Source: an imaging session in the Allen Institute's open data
# A still picture, a flickering cortex: bouts of 4 Hz rhythm in the visual cortex of a mouse in early training

For an hour this mouse faced stripes that stood still for many seconds at a time. Its primary visual cortex did not stand still. About every three seconds, for much of the time the animal was at rest, the cells that carried the picture dimmed together. The network beat four or five times at 3.8 Hz, and then the cells came back. This happened 886 times, and it all but stopped when the screen went grey.

The mouse also ignored most of the events it was being paid to report, so the rhythm looks like an obvious culprit. It was not: the mouse answered just as often when an event caught its cortex in the middle of a bout. The long, steady viewing exposed other things too. Some cells took six seconds to reach their full response, horizontal gratings left a negative trace for more than ten seconds, and the code for vertical stripes sometimes turned inside out when the animal moved.

## The circuit and the experiment

Primary visual cortex (V1) receives the retinal image through the thalamus, mainly in layer 4, and passes it up to layers 2 and 3. Many of its neurons prefer edges of one orientation. Some also care exactly where the light and dark stripes fall. The sparse layer 1 above them holds inhibitory neurons and fibres from distant areas.

The mouse was a seven-month-old male with a fast calcium indicator, jGCaMP8s, concentrated in the cell bodies of excitatory and inhibitory neurons alike. The recording followed 3,682 cells in a column 400 µm wide, at eight depths from 49 to 321 µm. That runs from about layer 1 to the neighbourhood of upper layer 4. Each cell was sampled 9.5 times a second. Pairs of depths were visited in turn, so the column as a whole was sampled 38 times a second, fast enough to resolve the rhythm. Responses appear at the very instant of a change, so neural timings are probably at least 0.05 s too early.

The task was an early stage of change-detection training. A stationary grating switched between vertical and horizontal 365 times, typically every 8.4 s, with no blank between. Each orientation came in two versions, one the other rotated by 180°, taken here to differ in stripe position. A lick within about a second of a switch earned water, and 24 switches brought it free. Five minutes of blank grey screen came before and after the task, and a repeated film clip ended the session.

The mouse worked in spells. It answered 69 of the 341 changes that came without free water (hits), with a median delay of 0.52 s, and let 265 pass with no lick (misses). It answered 67% of changes that followed a hit and 7% of those that followed a miss. These were mostly real detections, since it licked in only 11% of comparable change-free moments after a hit. It fidgeted on its wheel but almost never ran during the task.

## 1. A steady grating and a still body bring on the rhythm

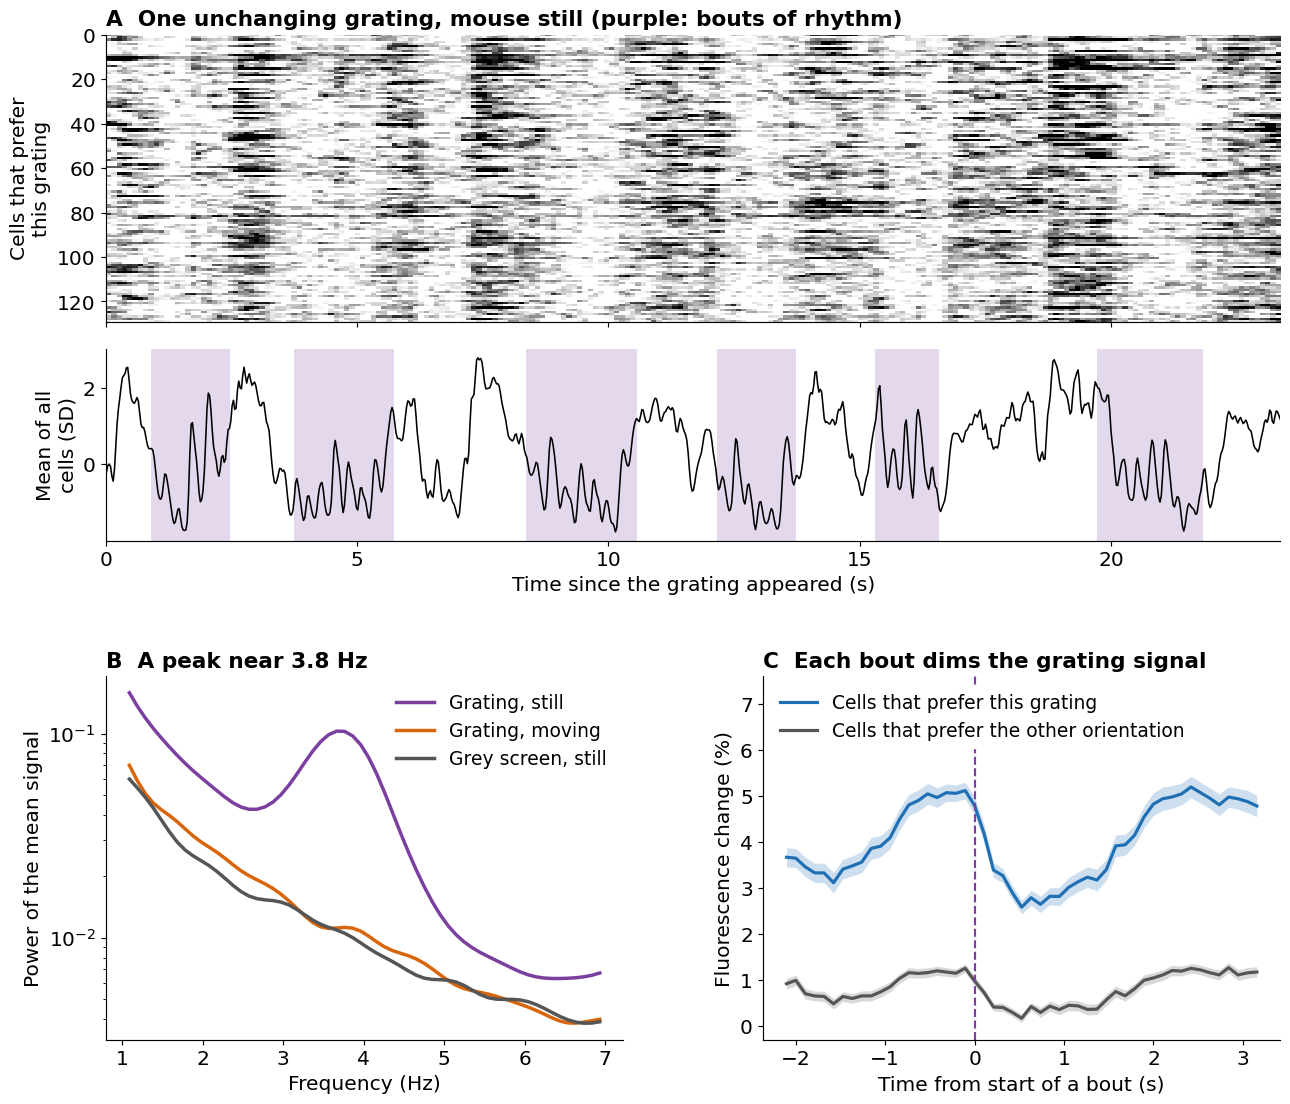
The rhythm filled 43% of the time in which the mouse sat still before a grating. A bout here means at least half a second of 3–5 Hz activity, stronger than 95% of what occurred during movement. Bouts lasted a median of 1.2 s and began a median of 3.2 s apart. Their frequency was stable, with eight in ten between 3.6 and 4.1 Hz. They grew somewhat more common over the hour, from 34% of still time in the first twenty minutes to about half in the last twenty.

Both the stillness and the picture mattered. Power at the rhythm's frequency was about eight times lower when the mouse moved before a grating, and equally low when it sat still before grey. Bouts filled 50% of still time in the last two minutes of gratings and 1% in the first two minutes of grey. Gradual drowsiness cannot easily explain so abrupt a fall. The film gave an intermediate 13%.

The beat was detectable in 86% of cells, and in 51% after the glow of surrounding tissue was subtracted in full. Breathing could shake the brain at a similar rate, but the cells argue against that. Virtually all of them brightened in the same half of the cycle, whereas a shifting focus should brighten some and dim others. Bouts were 1.4 times as prevalent under vertical stripes as under horizontal ones. Most tellingly, strongly tuned cells beat about twice as hard when their own preferred grating was on the screen, although it made them only 14% brighter.

Electrical recordings have described a similar event: a visually evoked 3–5 Hz oscillation that lowers the responsiveness of V1 neurons (Einstein and colleagues, 2017). It has been tied to the loop between thalamus and cortex and likened to the human alpha rhythm (Nestvogel and McCormick, 2022), though its origin is still debated. A voltage-imaging study, counting by its own criterion, found about 0.025 bouts per second on a blank screen (Communications Biology, 2026). This mouse had 0.03 per second on grey and 0.25 per second on gratings. A plausible guess is that steady visual drive, arriving while arousal is low, repeatedly tips the loop from continuous firing into rhythmic bursts.

## 2. Each bout dims the picture without erasing it

Activity fell significantly during bouts in 67% of cells, or 42% with the surrounding glow fully removed. The grating signal, meaning the extra activity a cell shows for its preferred grating over the other orientation, dropped to 64% of its level between bouts. Estimated firing, which is less smeared in time than fluorescence, dropped to 41%. For comparison, movement raised the fluorescence signal to 129%. About a third of the gap in this signal between rest and movement was therefore due to time spent in bouts.

The message survived. A single tenth-of-a-second snapshot of half the cells gave the correct orientation 98.7% of the time during bouts and 99.7% between them, on trials not used to build the readout. Estimated firing gave 87% and 94%.

A small group went the other way. Activity rose during bouts in 123 cells, 3% of the total. They made up 12% of the sparse top plane (18 of 146), 3–7% of cells between 90 and 201 µm, and about 1% or less below that. The top-plane excess survived removal of the surrounding glow. Because neurons in layer 1 are inhibitory, some of these cells may help to hold the others down. Their identity was not measured, and they could equally be cells released from inhibition when their neighbours fall quiet.

## 3. The rhythm does not explain the misses

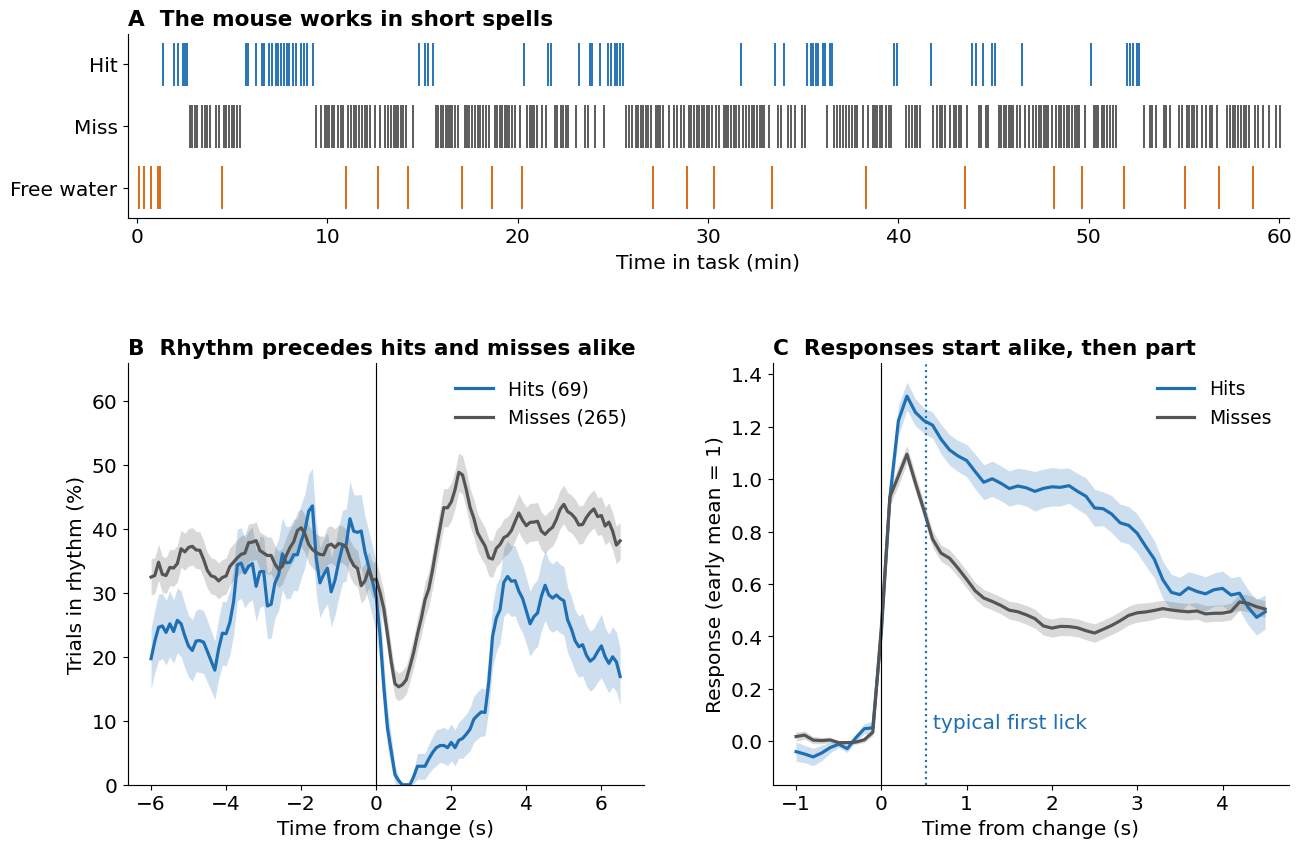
In the three seconds before a change, the rhythm was present 36% of the time ahead of hits and 36% ahead of misses. The mouse answered 23% of changes that arrived during a bout (27 of 116) and 19% of the rest (42 of 218), with the same delay. Rhythm was scarcer three to six seconds before hits, but the mouse was then often finishing its previous reward. Even during spells of work, the cortex slipped into bouts between one change and the next.

The change itself broke the rhythm. On misses, a bout in progress was still running 0.4–1 s after the change 16% of the time, against 44% when nothing changed. The first rise in activity was 97% as large from within a bout as from outside one, although it started from a lower level.

V1 also registered the changes that the mouse ignored. Within 0.3 s, the population revealed which of the two horizontal gratings had appeared on 130 of 133 misses and on all 35 hits. The vertical pair was harder to read, especially on hits (section 6). Over the first 0.2 s, the response on hits was only about a tenth larger than on misses, at the margin of error.

Then the two parted. The response on hits was 28% larger at 0.3–0.5 s and about twice as large at 1–3 s. After a miss the rhythm rebounded, filling 42% of the period from 1.5 to 3 s. After a hit it filled 8% of that period and returned at about three seconds. The wheel began to move about 0.3 s after the change on hits, so this later advantage cannot be separated from acting and being rewarded. Even 14 free water drops that drew no prompt lick held the rhythm down to 14%, which suggests general arousal, though six of them drew a fidget.

Activity before the change did carry some warning. It ranked a hit above a miss 74% of the time, but simply knowing how recently the mouse had licked did better, at 86%. The warning persisted among changes that followed a hit (73%), and was weaker and uncertain following a miss.

The mouse also began 52 bursts of licking with no change to prompt them. The rhythm fell from 37% of the time shortly beforehand to 3% around the lick. Population activity was halfway to its peak about 0.3 s before the tongue touched the spout, and about a quarter of a second ahead of the wheel. A rise in arousal or an unrecorded facial movement probably reaches V1 first. Taken together, these results suggest that the mouse's failures lay in its willingness to act, beyond V1. A fainter change might well have been lost in a bout.

## 4. Fast cells announce a grating and slow cells grow into it

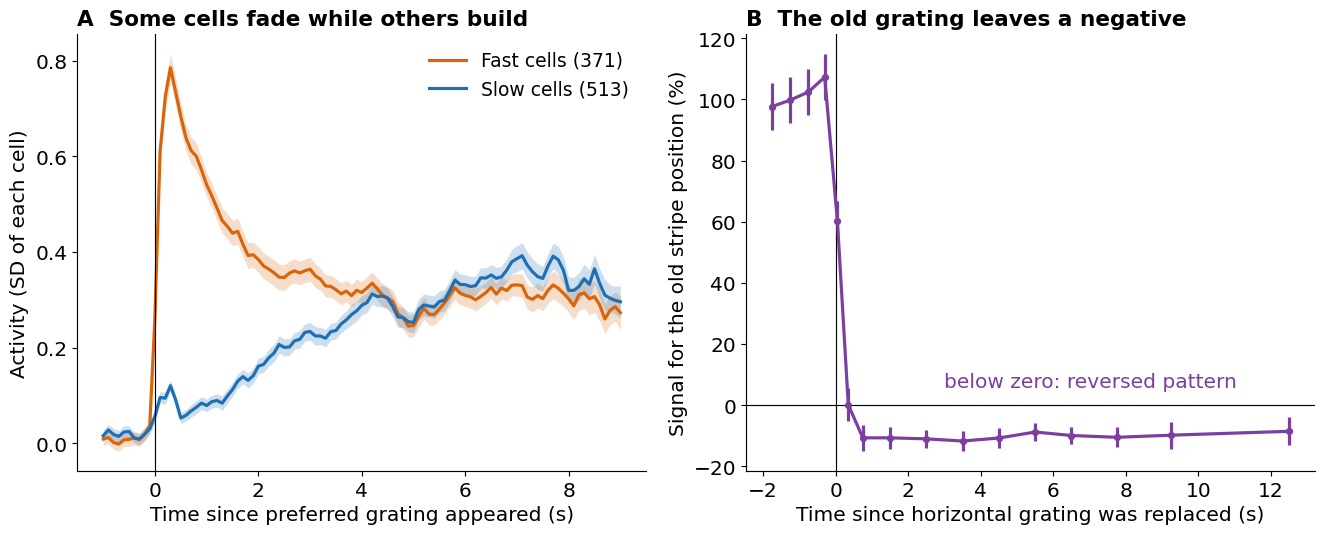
Between three and six and a half seconds after a change, 67% of cells still distinguished among the four gratings, against 0.2% with shuffled labels. Most did so weakly. The grating explained more than a quarter of the trial-to-trial variation in 11% of cells.

This lasting signal did not wear out. In tuned cells it amounted to a fluorescence change of 3.5% at 3–6.5 s, 3.4% at 10–15 s and 4.0% beyond 15 s. Nor did responses on misses weaken over the hour.

The steady average hid two opposite time courses, at the ends of a continuum. Of 1,650 tuned cells picked on half the trials, 371 were fast, with a first-second response more than one and a half times their late one. Another 513 were slow, with a first-second response less than half their late one. The other trials confirmed the difference (correlation 0.92). Fast cells peaked at about 0.3 s and settled to some 40% of that peak. Slow cells barely marked the change, reached half strength after roughly two seconds, and levelled off at about six.

The slow rise is unlikely to be a sluggish indicator, because the same cells lost half their signal within 0.4 s when the grating left. It is not licking either, since it was the same on misses. Slow cells made up 49% of tuned cells at 90 µm and 19% at 321 µm, while fast cells rose from 14% to 39% over the same range.

Depth thus went with how a response began, but the lasting picture was no speciality of the surface. Fast cells ended up about as active as slow ones, and 79% of cells at 321 µm held a lasting preference, against 53% in the noisier plane at 90 µm. One guess is that inhibition recruited by the change wanes over seconds and gradually releases the slow cells. Another is that they are recovering from the previous grating. A brief flash might have made many of them look unresponsive.

## 5. The previous grating leaves a long negative trace

When a horizontal grating gave way to a vertical one, the pattern that marked its stripe position vanished within half a second and then reversed. Cells that favoured the departed version were now less active than they were after the other version. Of 695 cells that clearly told the two horizontal gratings apart, 76% showed this reversal.

The negative trace was about 10% as strong as the original signal, and it hardly decayed. It measured 11% at 1–3 s, 10% at 7–10 s, and 8% beyond 10 s in the 46 trials that lasted long enough. At 3–6.5 s into a vertical grating, the population identified which horizontal grating had come before on 93% of held-out trials, where shuffles gave 51%. The trace was present in raw fluorescence and on misses, and it was slightly stronger after longer exposures (rank correlation 0.23).

It even reached the next horizontal grating. The stripe-position signal was 13% weaker when the same version had been shown two gratings earlier, though this evidence is more modest (p = 0.01).

Simple fatigue of the recorded cells is not the whole explanation. A set of 277 cells that had only faintly distinguished the two horizontal gratings still identified the departed one on 77% of trials, about as well as they identified the one on the screen. More probably the adaptation lies in their inputs, tied to places in the image, as in the negative afterimage that people see after staring at a pattern. The retina is a natural candidate. Whether the mouse perceived anything is unknown, and faint image retention by the monitor was not ruled out.

## 6. The code for vertical stripes can flip when the mouse moves

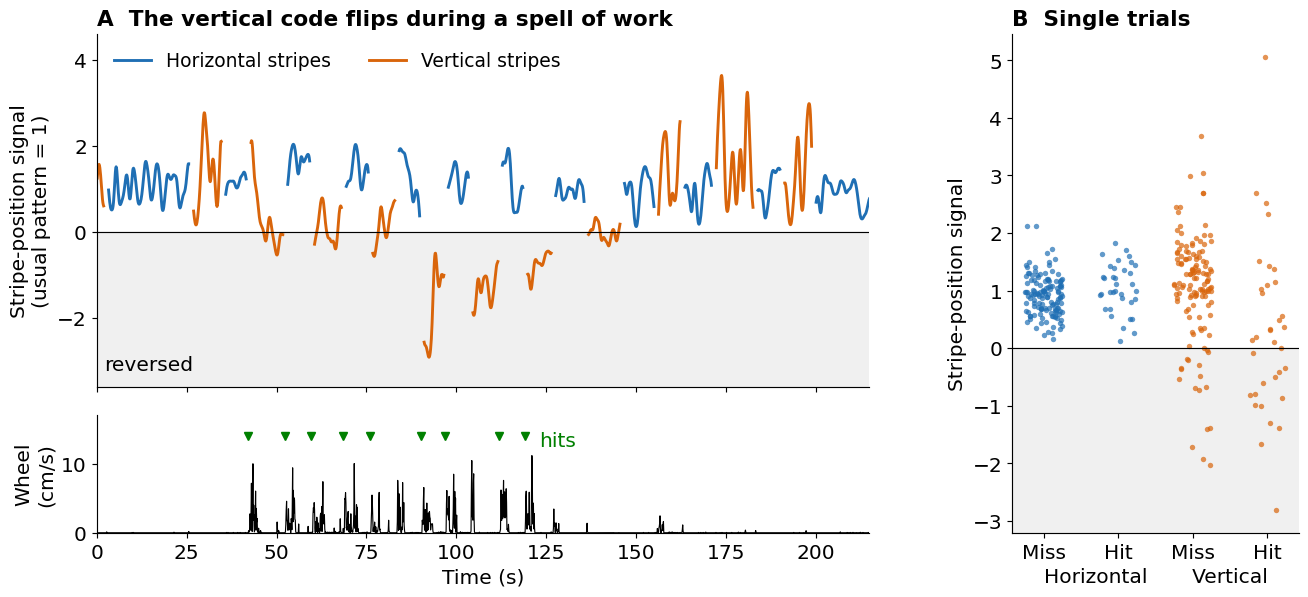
Across the session, 38% of cells distinguished the two horizontal gratings but only 11% distinguished the two vertical ones. At least part of the reason is that the vertical code would not stay put.

The horizontal pattern had its usual sign on every one of 183 presentations. The vertical pattern was reversed on 38 of 182, strongly in about half of these, so that one version drove the cells that normally preferred the other. Reversals occurred on 44% of hits and 13% of misses. They also persisted. After one reversed presentation, the next vertical grating was reversed 45% of the time, against 14% otherwise, although a perfectly normal horizontal response lay between them.

The code could flip in the middle of an unchanging grating. It did so in 12 of 125 separate three-second stretches that contained a wheel movement, and in 4 of 340 without one. The horizontal code never flipped, in 455 such stretches. A general change in gain, or movement of the brain, would not be expected to single out one orientation.

A sideways shift of gaze would. It slides vertical stripes across the retina and leaves horizontal ones where they were. Head-fixed mice are known to make rapid eye movements almost wholly in the horizontal direction, together with attempted head turns (Zahler and colleagues, 2021). The likely story is that this mouse shifted its eyes as it set to work and held them there for tens of seconds. Eye position was not available, and the stripes' orientation is taken from their nominal angles, so this remains an inference. If it is right, what looks like an effect of engagement on tuning is a faithful report of a displaced image.

## 7. The cells that answered nothing lie near the surface

Only 13% of cells showed no grating preference, no rise at a change and no repeatable response to the film. The figure was 19% with the surrounding glow fully removed. Such cells made up 38% of the top plane, 32% at 90 µm, 15% at 165 µm, and 4% or less from 201 µm down.

About a third of them still dimmed during the rhythm, but much of that may be borrowed from their surroundings, since the share fell to 12% under the stricter correction. Their silence needs caution too. The four upper planes gave weaker signals than the four lower ones, and making the lower planes equally noisy roughly tripled their share of unresponsive cells. That narrowed the gap without closing it. Sparse, choosy firing in upper layer 2/3 may account for the rest, because four gratings and one clip sample very little of vision.

## What the session adds up to

In this one mouse, V1 held an accurate account of a stationary scene whether or not the animal was using it. The strength of that account swung every few seconds with an internal rhythm, and its detail depended on what had been seen before and probably on where the eyes pointed. A large change cut through the rhythm and was registered on hits and misses alike. What mainly set a hit apart in V1 came afterwards, as the mouse moved and drank: about three seconds in which the rhythm stayed away and the picture stayed strong.

